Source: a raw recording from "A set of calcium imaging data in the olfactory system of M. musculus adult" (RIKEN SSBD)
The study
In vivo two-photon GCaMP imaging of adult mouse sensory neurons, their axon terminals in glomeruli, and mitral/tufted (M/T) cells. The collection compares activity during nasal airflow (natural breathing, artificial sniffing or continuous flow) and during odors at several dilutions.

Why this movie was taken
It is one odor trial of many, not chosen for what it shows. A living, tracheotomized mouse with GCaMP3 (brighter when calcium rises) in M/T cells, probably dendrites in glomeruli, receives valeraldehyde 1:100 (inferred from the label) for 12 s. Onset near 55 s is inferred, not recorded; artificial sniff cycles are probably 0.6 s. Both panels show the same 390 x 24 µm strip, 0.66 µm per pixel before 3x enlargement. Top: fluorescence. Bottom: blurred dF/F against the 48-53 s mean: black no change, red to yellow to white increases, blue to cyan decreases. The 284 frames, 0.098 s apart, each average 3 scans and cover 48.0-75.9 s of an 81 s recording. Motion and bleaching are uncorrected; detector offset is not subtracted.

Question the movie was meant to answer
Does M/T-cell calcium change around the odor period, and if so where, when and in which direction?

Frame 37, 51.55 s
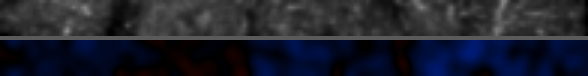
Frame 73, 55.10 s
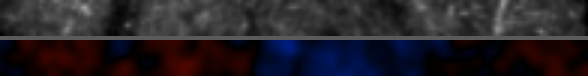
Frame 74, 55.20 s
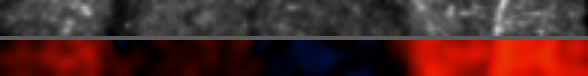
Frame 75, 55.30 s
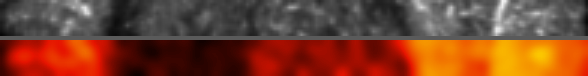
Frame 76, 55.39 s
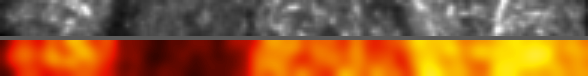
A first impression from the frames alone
The central tufts switch phase group: in step with the bright-process tufts during odor, with their late-phase neighbour afterwards. Notes and summary measured the central tufts pulsing nearly in step with the bright-process tufts during odor and about half a cycle apart after it. In three other trials they were also out of step before odor. The fourth territory pulsed against the bright-process tufts throughout the odor, and its later pulses mostly coincide with the central ones. One reading is that the fourth territory keeps a late phase, while the central glomerulus moves between an early odor-driven phase and a late airflow- or inhibition-set phase. M/T phase is known to depend on both excitation and inhibition. A reversible phase change shared across a glomerulus, with its neighbour as the late reference, goes beyond an ordinary increase in response. The cause is a guess.

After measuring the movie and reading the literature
Odor moves one glomerulus earlier in the sniff
In a mouse smelling valeraldehyde, one cluster of olfactory-bulb output dendrites pulsed early in each sniff during the odor and about half a cycle out of step with a neighbouring cluster afterwards; in three of four trials this was a return to its pre-odor timing, but in this movie it had started out in step.

Untested first: nothing here identifies the cause. Airflow, sensory-axon calcium and inhibition block are absent, and trial 2 was unavailable. What follows is one glomerulus in four trials.

Four territories pulse with the artificial sniff at 1.67 Hz. The bright-process territory serves as a clock: its phase before and after odor agrees to 0.02-0.04 cycle. Against it, the central territory was antiphase in 1 of 64 cycles during valeraldehyde and in 48 of 48 afterwards. It leads the clock by 0.11-0.18 cycle during odor, uniformly across the glomerulus.

The first reader needs three corrections. In trials 3-5 the odor shift is about 0.3 cycle, roughly 190 ms, not half. Only those three of four trials go late, early, late; in the main movie central was in step before odor (0 of 10 cycles antiphase) and became late only afterwards. The fourth territory opposes the clock during odor (61 of 64 cycles) and after (46 of 48), but before odor only in 20 of 40, so it is no fixed late reference.

Simple artefacts do not explain the odor shift. An indicator model moved phase by at most 0.034 cycle. Sniff-rate lateral motion is below 0.1 pixel. Subtracting the dark gap, even twice, leaves odor and post phases within 0.02 cycle, and three-scan averaging adds the same offset to every phase.

The best explanation is early odor-driven excitation over a separate late component. I had suggested that raised fluorescence reveals inhibition. The test went against it: late amplitude stayed steady while fluorescence fell in the main movie, and the fourth territory had similar baseline without a late pulse. The amplitude minimum at offset is also expected from an instant switch. Inhibition remains a guess from precedent.

That precedent is the nearest opened paper: putative mitral cells fire earlier during excitatory odor, by about 60 ms (PMC7378796). The probable source, Iwata et al. 2017, concerns phase coding by airflow and odor but could not be opened. This is a new case of a known kind.

What is left as possibly new is that trial 1 lacked the late resting pulse that trials 3-5 show, with central baseline lower and bright-process baseline higher. The weak trial-1 pulse is sensitive to light spread (8.3 to 2.6 after subtraction), though the absence of a late pulse is not. Odor history, residual odor, plane or state change are all open. Trial 2 and airflow-only recordings before any odor would decide.

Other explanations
1. GCaMP3 nonlinearity and decay overlap. A fixed-phase model (tau 0.1-0.8 s, Hill 1-3, three K and gain values) moved phase by at most 0.034 cycle vs 0.30-0.33 measured. State-dependent decay was not modelled. Probability 0.03.

2. Out-of-focus light from early neighbours. Subtracting the dark-gap trace once or twice changes odor and post phases by at most 0.02 cycle in 4/4 movies. AGAINST a firm main pre-odor phase: the weak pulse drops from 8.3 to 4.6 to 2.6 and moves from -0.06 to -0.11 to -0.28. It never becomes the late 16-20 pulse of trials 3-5, so the missing late pulse is firmer than the in-step phase. 0.05 for the odor shift; 0.3 for the main pre-odor in-step phase.

3. Sniff-locked motion or focus. Lateral modulation below 0.1 px; axial motion not measurable. 0.03.

4. Sniff timing changed at odor. Bright-process moves at most 0.08 cycle; airflow not recorded. 0.03.

5. Averaging, smoothing or excerpting. Three-scan averaging gave the same -0.055 cycle offset for every input phase, so it cannot make a difference between epochs. Smoothing cannot reverse phase but makes tiles non-independent. The excerpt starts at 48 s, so earlier history is unseen. 0.02.

6. Main differs because of a slight plane change. Anatomy correlates 0.88-0.94 before odor; shift at most 2.6 display px. The late phase appears within the main movie itself, so a plane change is not required. 0.15 for the trial difference.

7. Tufted and mitral dendrites changing weights in one glomerulus. Not excluded and compatible with the best explanation. 0.35.

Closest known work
NEAREST OPENED: PMC7378796. Putative mitral cells move spikes earlier during excitatory odor (268.6 to 206.7 ms after inhalation); tufted cells do not; attributed to inhibition being overcome. Same: odor-driven advance from a late resting phase. Differs: whole-cell single-cell recording and about 60 ms; here about 190 ms in pooled glomerular calcium (3 of 4 trials), with a return after odor.

PMC5179112 (opened): modelling and optogenetics; sensory-evoked phase shifts mainly through intraglomerular inhibition. Differs: light stimulation, single units.

PMC6597857 (opened): artificial inhalation with GCaMP6f in mitral/tufted cells; suppression by clean air in some. Differs: 0.25 Hz; the passages read contained no odor phase reversal.

PMC8059884 (opened): diverse inhalation-linked glutamate dynamics by glomerulus and odorant. Differs: glutamate, and no before/after phase comparison in the passages read.

Iwata et al. 2017 (not opened): likely source and closest in subject.

LEFT AS NEW: only the trial-1 against later-trial difference in resting phase, one transition in one glomerulus.

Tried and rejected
Indicator model as the cause; lateral motion; changed sniff clock; light spread as the cause of odor or post phases; three-scan averaging; one stray subregion; saturation. Dropped from my own reading: late amplitude tied to raised fluorescence, and the amplitude minimum as evidence for addition (both failed). Dropped from the first reader: the fourth territory as a constant late reference, and 'reversible' for this movie. Searches returned no report of a first-trial change in resting phase; they cover open titles and abstracts only.

